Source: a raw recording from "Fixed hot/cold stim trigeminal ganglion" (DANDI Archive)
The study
Two-photon calcium imaging in larval zebrafish while flowing water is warmed and cooled in a fixed sequence. The target is the trigeminal ganglion, which holds somatosensory neurons of the head; the description also names the lateral hypothalamus.

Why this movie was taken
One of several planes per fish, each with its own run of the sequence; not chosen for what it shows. Fish 47, 6 days old, nac -/-; Elavl3-H2B:GCaMP6s, plane index 3. The indicator is in neuronal nuclei and brightens as calcium rises. The file name says 'vglut', possibly an unlisted second label. Single panel, 0-1073 s, 198 frames, each averaging 13 raw frames (5.4 s), so faster changes are blurred; 0.434 µm per pixel, lightly smoothed, fixed contrast, gamma 0.75. Water starts at 25 °C; cool near 88 s (20.5 °C); warm steps to 29.7 °C (185 s) and 32.4 °C (230-243 s), about 31 °C until 336 s; cooled to 19-20.5 °C (430-524 s); about 25 °C (564-640 s); about 30-31 °C (683-774 s); cooled to 19.6 °C (981 s); about 27 °C at 1040 s. No motion or bleaching correction; sideways or depth shifts can mimic activity. Neighbouring brain and ganglia may be in view; no structures are labelled, and orientation may be rotated or mirrored.

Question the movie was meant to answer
Do nuclei in this plane change brightness with water temperature, and if so which, where and when?

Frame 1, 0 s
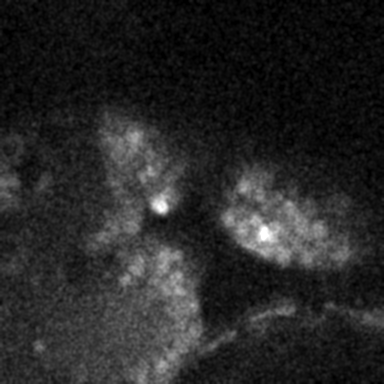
The trigeminal ganglion carries temperature, touch and chemical signals from the head: its neurons send one branch to free endings in the skin and another into the hindbrain. In larval zebrafish, other work shows that some of these neurons respond to heating, partly through TRPV1, while cool-responsive ones are less well defined. Opening of such channels depolarises the neuron and calcium enters; some reaches the nucleus, where H2B-GCaMP6s reports it with a smoothed, delayed rise. The coming cool and warm steps will test which neurons follow temperature itself, its change, or neither.

The compact oval cluster of packed nuclei, separated by a dark gap from the broader tissue, is probably the ganglion, though a neighbouring cranial ganglion such as the anterior lateral line's remains possible. The broader tissue, with cell-rich bands beside a dimmer, more uniform zone, is probably brain with neuropil, but this plane alone cannot settle that.

At 25 °C, most nuclei in the cluster glow at a modest level, while one near its middle is far brighter, as is another at the edge of the opposite tissue. These could be tonically active neurons or simply strong expressers; only their changes during cooling and warming can tell.

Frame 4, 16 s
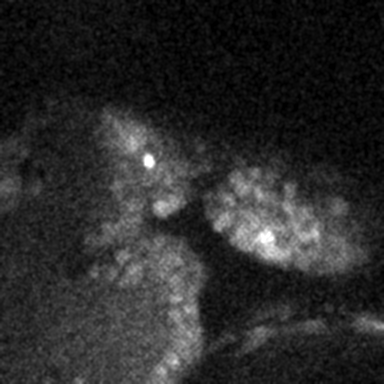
The water is still at 25 °C, so nothing here can be a thermal response. Most of the change is probably the head settling relative to the focal plane, so that the optical section now cuts a different layer of cells. The evidence is that everything changes together: the cluster's outline broadens toward the brain and narrows the gap, its mosaic of nuclei is rearranged, the brain's cell-rich band shows a different pattern, and the thin curved layer beyond the cluster shifts and partly fades.

Against that background, a small, sharp nucleus in the brain tissue, absent at first, becomes intensely bright, while the bright one at the brain's edge dims steadily. A spontaneous calcium rise and decay could look like this, but cells entering and leaving the section explain both just as well. The cluster's brightest nucleus stays bright but spreads and softens. Baselines taken now would be unreliable for judging the coming cooling.

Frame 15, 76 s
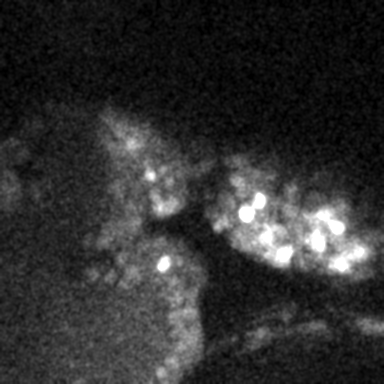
A subset of the cluster's neurons has probably just fired strongly, admitting calcium that lifts nuclear GCaMP6s. From 16 to 65 s their nuclei kept nearly the same mosaic, so this stretch gives a usable baseline despite my earlier concern. By 76 s roughly eight to ten nuclei, scattered but densest toward the end away from the brain, have brightened severalfold. Dim neighbours and an unchanged outline argue against a focus shift.

The water is probably already falling toward its 20.5 °C trough near 88 s, making these candidate cooling-responsive neurons. A change in flow or a bout of movement could also recruit mechanosensory cells, so repeat cooling is the test.

In the brain, the nucleus that flared at 16 s dimmed by 38 s while its surroundings held still, favouring a spontaneous calcium transient. A close neighbour brightened later. Another brain nucleus, faintly raised at 65 s, is now intense; its head start suggests it need not be driven by the cluster.

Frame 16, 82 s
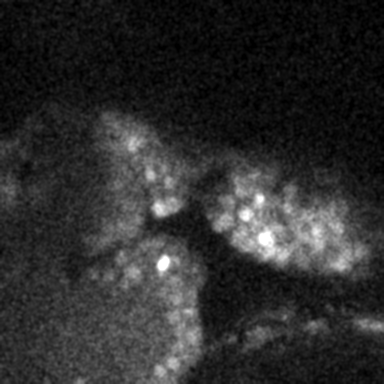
The neurons that lit up have probably stopped firing, and calcium is leaving their nuclei while the water is still cooling toward its trough. By 82 s the nuclei toward the end away from the brain keep only about a quarter to under a half of the extra signal they had at 76 s, while the close pair nearer the brain keeps most of its own. Nuclear GCaMP6s in larval zebrafish has a published decay of about 3.5-4.1 s (PMC8154985), so this loss in one 5.4 s sample is what the end of firing would produce and needs no focus shift. The burst was therefore brief and does not follow cold itself. It would fit phasic neurons sensing the onset of cooling, or touch-sensitive cells excited by flow or movement.

The cluster's bright middle nucleus becomes more compact, with a hint of the same at the brain's edge, as both looked at 0 s, so the optical section is probably shifting slightly alongside. The intense brain nucleus holds steady, arguing against a general loss of signal, and stays active separately from the cluster's burst.

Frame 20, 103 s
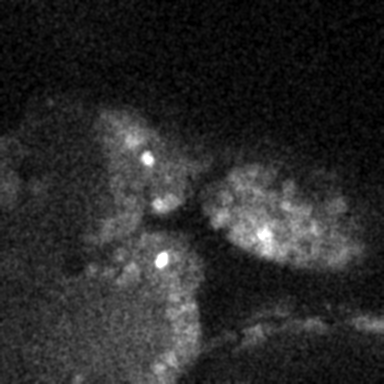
Most of the cluster's neurons are quiet through the cold trough near 88 s, which weakens the case for cells that fire steadily while the water is cold. The close pair that outlasted the burst has nearly sunk into its neighbours by 87 s and does not recover. Only the bright middle nucleus stays bright to 103 s, and it was equally bright before the cooling, so it is more likely a strong expresser or tonic cell than a neuron decaying from a cooling response.

The clearest new activity is in the brain. In the lobe nearest the cluster's brain-facing side, the nucleus that flared at 16 s jumps again from near background at 93 s to intense by 98 s and stays so. The already active nucleus in the other brain lobe fades to 93 s and returns at 98 s, so it was not as steady as I implied. Their shared timing suggests common input, perhaps tied to movement or the end of cooling. Focus changes could contribute, but the cluster barely changes from 93 to 98 s, favouring calcium for the new flare.

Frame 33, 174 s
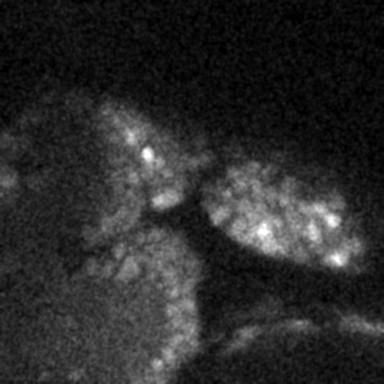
A group of the cluster's neurons has probably been excited as the first warming step nears its end, with the water at about 29 °C. Through the return to 25 °C the cluster stayed quiet to 163 s; roughly four or five nuclei at the end away from the brain rise at 169 s and stand clearly above their neighbours by 174 s. The brain-facing half largely keeps its mosaic, favouring local calcium entry. The thin layer beyond smears in the same two samples, so the fish probably moved, and some contribution from refocusing is possible.

The 76 s burst was densest at this same end. If the same cells fired, they may detect temperature change in either direction, or mechanical effects of movement or of switching flow; separate warm and cool cells could also be mixed there.

The cluster's bright middle nucleus stays bright throughout, as expected of a strong expresser or tonic cell. In the brain, the nucleus that flared at 98 s fluctuates but persists to 174 s, whereas the one in the other lobe, active since 76 s, fades from about 109 s and is gone by about 120 s, weakening the idea of shared input.

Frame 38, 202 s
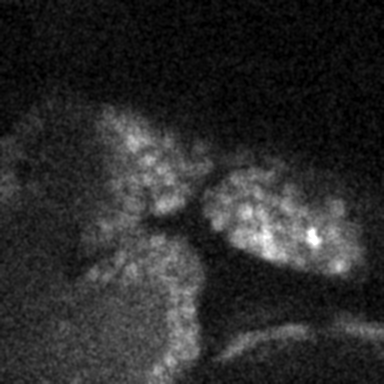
One or two adjacent neurons in the cluster's outer half, away from the brain, are probably being excited by sustained warmth. Their signal is barely visible at 185 s, when the water reaches about 29.7 °C, then climbs to a sharp point by 196 s and a larger, intense spot by 202 s. A build-up over several samples suits nuclear GCaMP6s following continued calcium entry, as expected of a heat-sensitive neuron, though TRPV1 involvement is only a guess.

The 174 s group, by contrast, vanished within one sample while warming continued, so I gave its warm-onset reading too much weight: brief movement or refocusing could explain it. Two of its sites, this one and one at the outer tip, are bright again at 202 s, so some of those cells may be genuinely warm-responsive.

The brain's persistent bright nucleus fades from 196 s and is nearly lost at 202 s, but more of its neighbours become distinct and the thin layer changes shape. A depth shift probably contributes to this last step, including the tip's reappearance.

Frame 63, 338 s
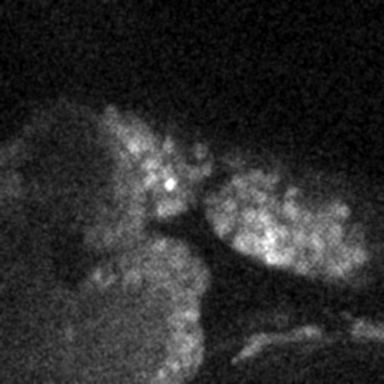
Neurons in the cluster's outer half probably keep firing in brief bursts while the water stays warm, rather than firing steadily. After 202 s the outer group flares at 207-212 s and again at 223 s, to about 2.5 times its resting signal. It flares again at 245 and 256 s and more weakly, about 1.5 times, at 272, 283, 294, 310 and 338 s, mostly sinking back between flares. My "sustained warmth" reading at 202 s therefore becomes repeated, waning bursts, as adaptation or channel desensitisation would give. Several flares come with little change in the surrounding tissue, favouring calcium over refocusing, but movement provoked by the heat remains an alternative to heat-gated firing.

The steadier warm signal is in the brain lobe facing the cluster. A nucleus near its middle climbs from about 207 s, is high by 234 s and stays near three times its earlier level to 338 s; a dimmer one at the lobe's upper border rises over the same period. Both may follow warmth, though the section has also shifted, so the coming cooling is the test. Their neighbour that fired at 98 s flares at 223 s and keeps fluctuating.

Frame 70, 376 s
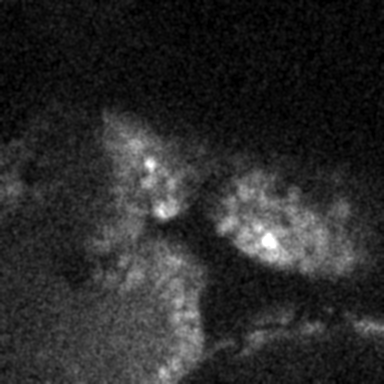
The optical section is probably sliding to a different layer of cells as the water starts to cool, so little here can be credited to cold sensing. From 359 s the cluster narrows, its gap from the brain widens, its mosaic is rearranged, and the thin layer beyond breaks up. Cooling itself could drive this by contracting the mount or medium. The bright nuclei now in the cluster's middle and at the brain's edge resemble those noted at 0 s, so the section is probably returning toward its starting depth.

The two brain nuclei that stayed bright through the warm period fall as the water cools: the mid-lobe one loses about two-thirds of its rise by 376 s and the upper-border one nearly all. At 359 s the section already resembles that of 163-180 s, when both were dim, yet both are still raised. Depth alone therefore does not explain them, and warmth-following is favoured, although the shift compromises the rest of the test. The cluster's middle nucleus builds up over several samples, more like a strong expresser entering focus than a cooling burst. One outer-edge nucleus brightens briefly at 359 s, perhaps a lone transient; nothing like the 76 s group burst is seen so far.

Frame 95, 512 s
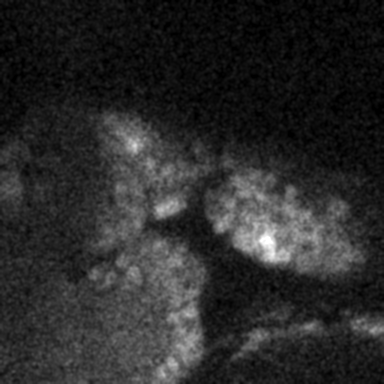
The cluster's neurons show no group response to this longer, deeper cooling: through 19-20.5 °C their mosaic of nuclei changes only gradually, and no sample contains anything like the 76 s burst. This weakens the idea that those cells signal cold itself. The middle nucleus stays bright, then softens from 468 s as the cluster widens toward the brain and the brain-edge nucleus flattens into a dimmer bar, so slow refocusing probably explains both.

The brain is more active, although the two warm-period nuclei have sunk to baseline by about 408 s and stay there through the cold. Two touching nuclei fire partly independently: the upper is bright at 398 s, the lower takes over at 419 s, both are bright at 447 s, both are nearly lost at 468 s, both return by 490 s and both are dim at 512 s. Switching on and off while the water stays cold, amid little-changed surroundings to 490 s, suggests intermittent spontaneous or movement-related firing rather than temperature tracking, though drift may contribute to the last loss.

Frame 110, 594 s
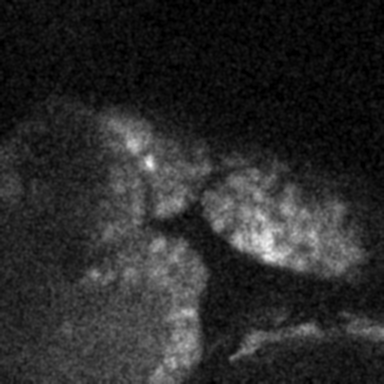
The cluster's neurons show no group response in any sample as the water rewarms from about 19 to 25 °C. The earlier return to 25 °C also left them quiet, so a rise in temperature alone seems insufficient to excite them. Heat-sensitive cells with a threshold above 25 °C would behave this way, but the outer-half cells bright at 202-223 s may no longer be in the section. The warming to 30-31 °C from about 683 s is the better test. The middle nucleus softens into its neighbours by 594 s while the brain-edge bar blends into its lobe, suggesting continued slow refocusing.

In the brain, the upper of the intermittently firing pair keeps a fairly regular beat. It peaks at 523 s, still in the cold, again at 561 s, with its neighbour following at 566 s, and again at 594 s, sinking to background in between. With the peaks at about 441 and 484 s, that is one transient every 33-43 s. Because the interval barely changes through cold, rewarming and steady 25 °C, the rhythm is probably generated within the brain or by regular movement rather than set by temperature; small focus shifts may exaggerate the abrupt losses.

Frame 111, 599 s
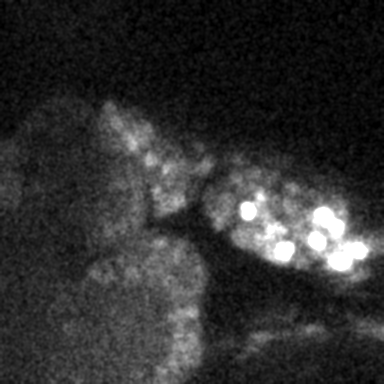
A subset of the cluster's neurons has probably just fired hard together, at a time when the water is steady near 25 °C. Within one 5.4 s sample about seven nuclei go from hardly distinguishable to saturated, five of them crowded at the end away from the brain, one at the lower edge and one in the brain-facing half, while many neighbours stay dim. Such selective brightening, far above anything in the cluster at 594 s, favours calcium entry over refocusing.

With no temperature step to drive it, this burst resembles the 76 s one in arrangement and suddenness, so my "cooling-responsive" reading of those cells now looks doubtful. The thin layer beyond the cluster fades and the brain's fine pattern shifts at the same moment, so the fish probably moved, exciting touch-sensitive neurons; a flow change or spontaneous firing remains possible. The brain's intermittently firing nucleus dims as the cluster lights up, giving no sign that the two are driven together, though the tissue shift may contribute.

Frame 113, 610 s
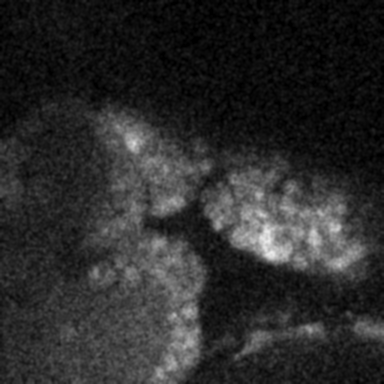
The cluster's burst ends within about 11 s: the neurons have probably stopped firing, and calcium is being pumped out while nuclear GCaMP6s relaxes. At 605 s the same nuclei are still recognisable in place but smaller and dimmer. Those in the brain-facing half have faded most, while several in the outer half stay near saturation. By 610 s the outer nuclei keep only about a fifth to a half of their extra signal, as faint remnants among their neighbours. This stepwise fall in place supports a real calcium transient, and the last step fits the decay of about 3.5-4.1 s published for this indicator in zebrafish (PMC8154985). The cluster's mosaic, the thin layer and the brain's pattern also shift slightly, but refocusing is not needed to explain the loss.

With water near 25 °C throughout, a brief burst that does not persist fits phasic touch- or movement-sensitive cells better than temperature coding, though spontaneous firing remains possible. The brain's intermittently firing nucleus does not return.

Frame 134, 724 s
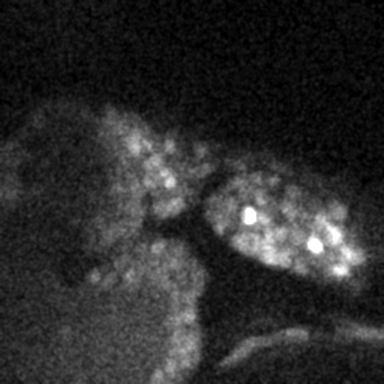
The cluster's neurons probably fire in repeated bursts soon after the water becomes warm, as in the first warm period. They stay quiet near 25 °C and at 686 s. At 692 s, with the water just above 30 °C, the outer group flares together to nearly three times rest, and it is almost back to rest by 697 s. It flares again at 703-714 s and at 724 s, now with a saturated nucleus in the brain-facing half. The sudden 692 s onset comes with a shift in the thin layer, whereas the later flares hardly disturb it. Heat-gated firing, or movement provoked by heat, would both give bursts that recur in warm water. The sites overlap those of the 599 s burst, so such cells could be polymodal.

The two nuclei in the brain lobe facing the cluster that stayed bright through the first warm period rise again from about 675-686 s and are high by 703 s. The section already looked much like this at 571-648 s in 25 °C water, when both were dim, so refocusing does not explain them; they are the best temperature-following cells so far.

At 632 s a lone upper-edge neuron of the cluster flares without a temperature step and is gone by about 648 s; the brain's intermittently firing nucleus peaks then and again near 664-670 s, in keeping with its own rhythm.

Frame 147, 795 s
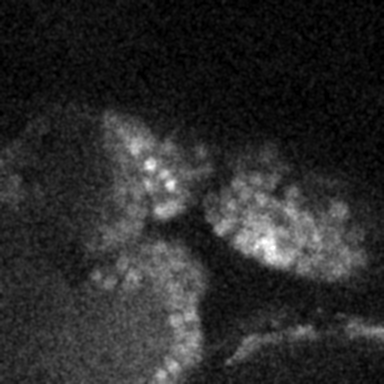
The cluster's neurons go on firing in brief bursts, then fall quiet shortly before the water begins to cool. Every nucleus that was saturated at 724 s is much dimmer by 735 s, but one outer pair stays somewhat raised at 741 s and the group flares again at 752-757 s, to about twice its resting signal, with the brain-facing nucleus taking part. From 763 s none flares, though the water is still at 30 °C or more until 774 s. These cells therefore report warmth in bouts rather than continuously. Heat-gated firing that adapts, or bouts of heat-provoked movement, would look alike here.

As cooling begins after about 774 s, no group burst appears. The bright nucleus toward the cluster's lower edge strengthens gradually, starting before the cooling, while the mosaic changes and the thin layer becomes patchier by 795 s, so slow refocusing, as at 376 s, is likely. In the brain lobe, the mid-lobe warm-period nucleus stays high to 795 s and the upper-border one declines only slightly, as expected while the water is still above about 28 °C. The intermittently firing neighbour becomes distinct from about 773 s, too early to credit to cooling.

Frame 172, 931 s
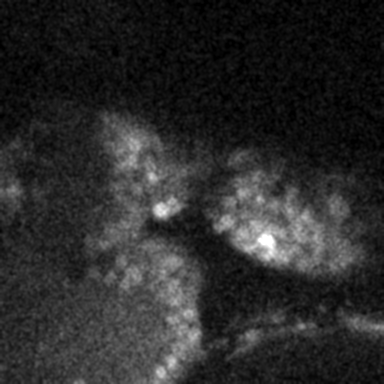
The cluster's neurons show no group response to this long cooling in any sample, their second prolonged fall without anything like the 76 s burst. That further weakens cold coding in these cells. The lower-edge patch instead sharpens slowly into a compact, saturated nucleus by 931 s, while the nucleus at the brain's edge becomes rounder and brighter. Both resemble the bright cells that appeared together during the 376 s cooling, so cooling probably shifts the section back toward the same layer; a slow calcium rise is possible but less likely.

In the brain, the mid-lobe warm-period nucleus falls sharply between 801 and 817 s, as the water drops from about 28 to 27 °C, and the upper-border one sinks more gradually, reaching its cold-water level by about 915 s. This repeats their loss in the first cooling and strengthens the warmth-following reading, with the section shift hastening it at most. The intermittently firing nucleus is lost by 817 s, returns by 839 s, is intense at 861 and 888 s, and is gone by 910 s. Its surroundings change little to 888 s, favouring a real calcium transient. Because it stops while the water is still cooling, intermittent spontaneous or movement-related firing fits it better than temperature tracking.

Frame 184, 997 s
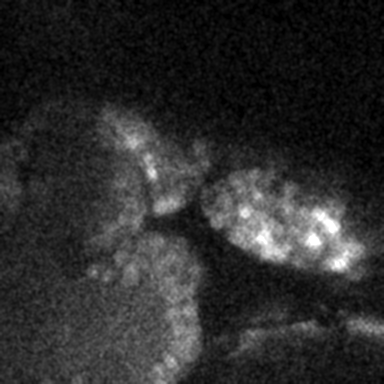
Several of the cluster's neurons have probably just fired together, as the water starts rewarming from its 19.6 °C trough at about 981 s. Through the last of the cooling, the trough and the first rewarming to 991 s they stay quiet. By 997 s, within one sample, roughly six nuclei rise from near background, most near saturation and mainly at the outer end, with a weaker one in the brain-facing half, while many neighbours stay dim.

The arrangement resembles the 599 s burst at steady 25 °C and the 76 s one during cooling, so temperature value or direction is an unlikely common trigger. Touch, movement or a flow change fits better, though warm-onset firing remains possible. The thin layer smooths and the brain pattern shifts in this step, so the fish probably moved.

In the brain lobe, two adjacent nuclei hand over rather than strictly alternate: the lower is bright at 937-942 s, both are bright at 953 s, the upper alone at 959-970 s, and the lower again, with the upper modest, at 991 s. A third flares at 948-953 s and fades over the next two or three samples. Such asynchronous firing during cooling suggests ongoing activity unrelated to temperature.

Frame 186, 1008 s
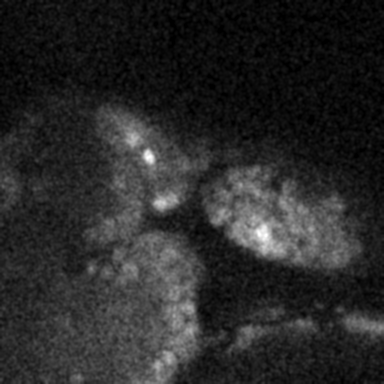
The cluster's neurons have probably stopped firing while the water is still warming toward 27 °C, so the burst did not report rising temperature continuously. By 1002 s the outer-half nuclei keep only about a quarter to a third of their extra signal and the one in the brain-facing half has merged with its neighbours; by 1008 s the outer end is nearly uniform. The thin layer keeps much the same shape from 997 to 1002 s, and the fall matches the decay published for nuclear GCaMP6s, so a real calcium fall explains it without refocusing. A brief response to movement, touch or flow fits, but a phasic warm-onset response is not excluded.

The lower-edge nucleus stays bright throughout, supporting a strong expresser or tonic cell rather than a burst member.

In the brain, the upper of the paired nuclei becomes intense at 1002 s as the cluster fades, and stays bright at 1008 s, while the lower one is lost. Their continued alternation again suggests firing independent of the cluster, though a slight tissue shift may contribute.

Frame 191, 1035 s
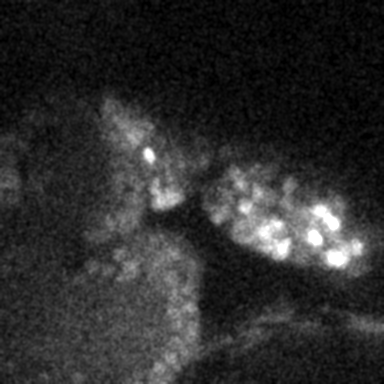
A subset of the cluster's neurons has probably fired together again, admitting calcium that lifts nuclear GCaMP6s within one sample. They stay quiet through 1029 s as the water warms; at 1035 s about seven or eight nuclei stand out, with the outer-end group saturated, another beside the lower-edge bright nucleus and a weaker one in the brain-facing half. Many neighbours remain dim, so refocusing alone is unlikely.

This second burst in one rewarming comes near 27 °C, whereas the 997 s one began close to the cold trough. With the steady 25 °C burst at 599 s, that argues against a shared temperature threshold, though some cells could still be warm-sensitive. The thin layer blurs and the brain-edge bar changes shape in the same step, so movement exciting touch-sensitive neurons is the likelier explanation; flow is another.

The brain's bright nucleus dims at 1013-1019 s but recovers by 1024 s, before the cluster fires, so its return was not triggered by this burst.

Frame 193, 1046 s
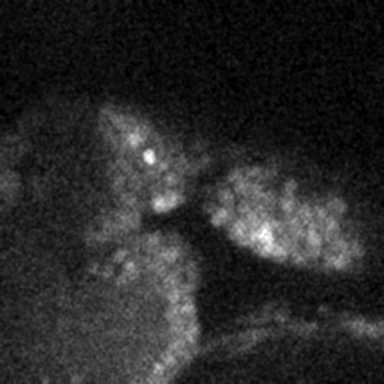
The cluster's burst ends within about 11 s, as at 610 and 1008 s, so its neurons have probably stopped firing while the water is near 27 °C. The decline is uneven. At 1040 s two touching nuclei toward the upper outer edge are still saturated, the other outer-end nuclei are smaller and dimmer, and the one in the brain-facing half has merged with its neighbours. By 1046 s the touching pair is lost too, leaving the outer end nearly uniform. Cells fading at different rates in place favours calcium clearance, with unequal firing or calcium load, over a simple focus shift, though the abrupt last step and altered mosaic suggest refocusing adds to it.

This repeated brief time course fits phasic, movement- or touch-driven firing better than reporting of warmth; a phasic thermal contribution remains possible. The lower-edge patch outlasts the burst but is softer.

In the brain, the bright nucleus dips at 1040 s and recovers by 1046 s as the cluster goes quiet, so its signal persists independently of the burst.

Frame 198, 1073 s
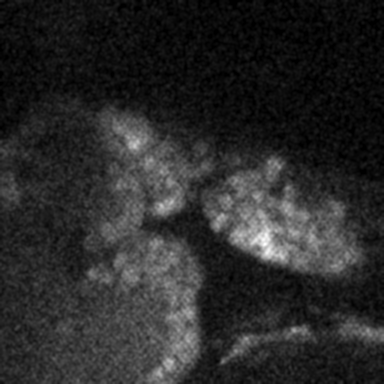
The brain's intermittently firing nucleus has probably stopped firing, leaving nuclear calcium to clear. It stays intense to 1057 s, is clearly dimmer at 1062 s and is almost lost among its neighbours by 1073 s. It keeps about half its extra signal per 5.4 s sample, a slower fall than the quarter or so that cluster neurons usually keep; firing that tapers off would slow it, so this does not make the cluster's falls suspect.

The cluster's neurons show no further group burst. One outer-half nucleus is raised only at 1051 s, too briefly to interpret. A nucleus emerges at the upper edge from 1068 s, but the cluster's brain-facing edge, the brain-edge bar and the brain's mosaic change as well, so slow refocusing is likely.

Over the whole run, the nuclei that best follow temperature are two in the brain lobe facing the cluster. They were raised through both warm periods and low in cold and 25 °C water, and they stay low now at about 27 °C. The cluster's outer group fires in brief bursts that are much commoner in warm water but also occur at 76, 599, 997 and 1035 s, so heat-gated firing and heat-provoked movement remain hard to separate.

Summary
Trigeminal neurons carry temperature, touch and chemical signals from the head to the hindbrain. When they fire, calcium enters and nuclear GCaMP6s brightens. The compact cluster is probably this ganglion, beside what is probably brain.

The cluster's neurons fired in brief group bursts concentrated at the end away from the brain. Bursts came during cooling (71-82 s), late in the first warming step (169-174 s), at steady 25 °C (599 s) and twice during rewarming (997 and 1035 s). They recurred through both warm periods, at 207-338 s with waning strength and at 692-757 s. The signal mostly faded within 5-11 s, roughly as fast as nuclear GCaMP6s decays. No sample of the two long coolings held a group burst.

In the brain lobe facing the cluster, two nuclei stayed raised through both warm periods and fell in both coolings. Others fired intermittently in cold, warm and neutral water, out of step with the cluster. The optical section also moved with temperature: the bright nuclei in the cluster and at the brain's edge at 0 s look similar at 931 s, but have softened at 594 and 1073 s.

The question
Largely yes for a few brain nuclei, partly for the cluster. Two brain-lobe nuclei follow warmth: the mid-lobe one was up at about 207-360 s and 692-806 s, and the dimmer upper-border one followed the temperature curve more closely. With the section at a similar depth, both were two to three times brighter at 29.5 °C or more than near 25 °C, so depth shifts alone do not explain them; both stayed low at 27 °C. The cluster's outer group was raised in 20 of 48 samples at 29.5 °C or more, against 9 of 127 below 27 °C. Its bursts are therefore linked to warmth but not specific to it, and they may reflect heat-provoked movement. Cold coding has no support in this cluster section. Another plane of the same fish holds nuclei beside or within the cluster that stay bright in the cold, so this does not speak for the whole ganglion. Uncertain anatomy and unrecorded movement limit the answer.

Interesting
1. The cluster's outer-end neurons repeatedly fire together, often as surrounding tissue shifts, and most often in warm water. They could be touch-sensitive cells excited by the fish's own movement, which heat promotes, or polymodal cells. Sure of the bursts, unsure of the cause. Test: record tail movement and flow, deliver local touch, and compare paralysed fish.

2. Two brain-lobe nuclei hold their signal through the warm plateaus while the cluster only bursts. They could integrate ganglion input into a lasting warmth signal, or receive warmth information from elsewhere. Fairly sure of the tracking, since other planes of this fish show similar nuclei nearby; unsure of the source. Test: motion-corrected volumetric imaging with stepped temperatures, then ablation of the ganglion.

3. One brain nucleus fires about every 33-43 s from 441 to 669 s, through cold, rewarming and 25 °C water, sometimes handing over to its neighbour. It could belong to a slow internal rhythm or follow regular movements. Moderate confidence. Test: longer recordings at constant temperature with eye and tail tracking.

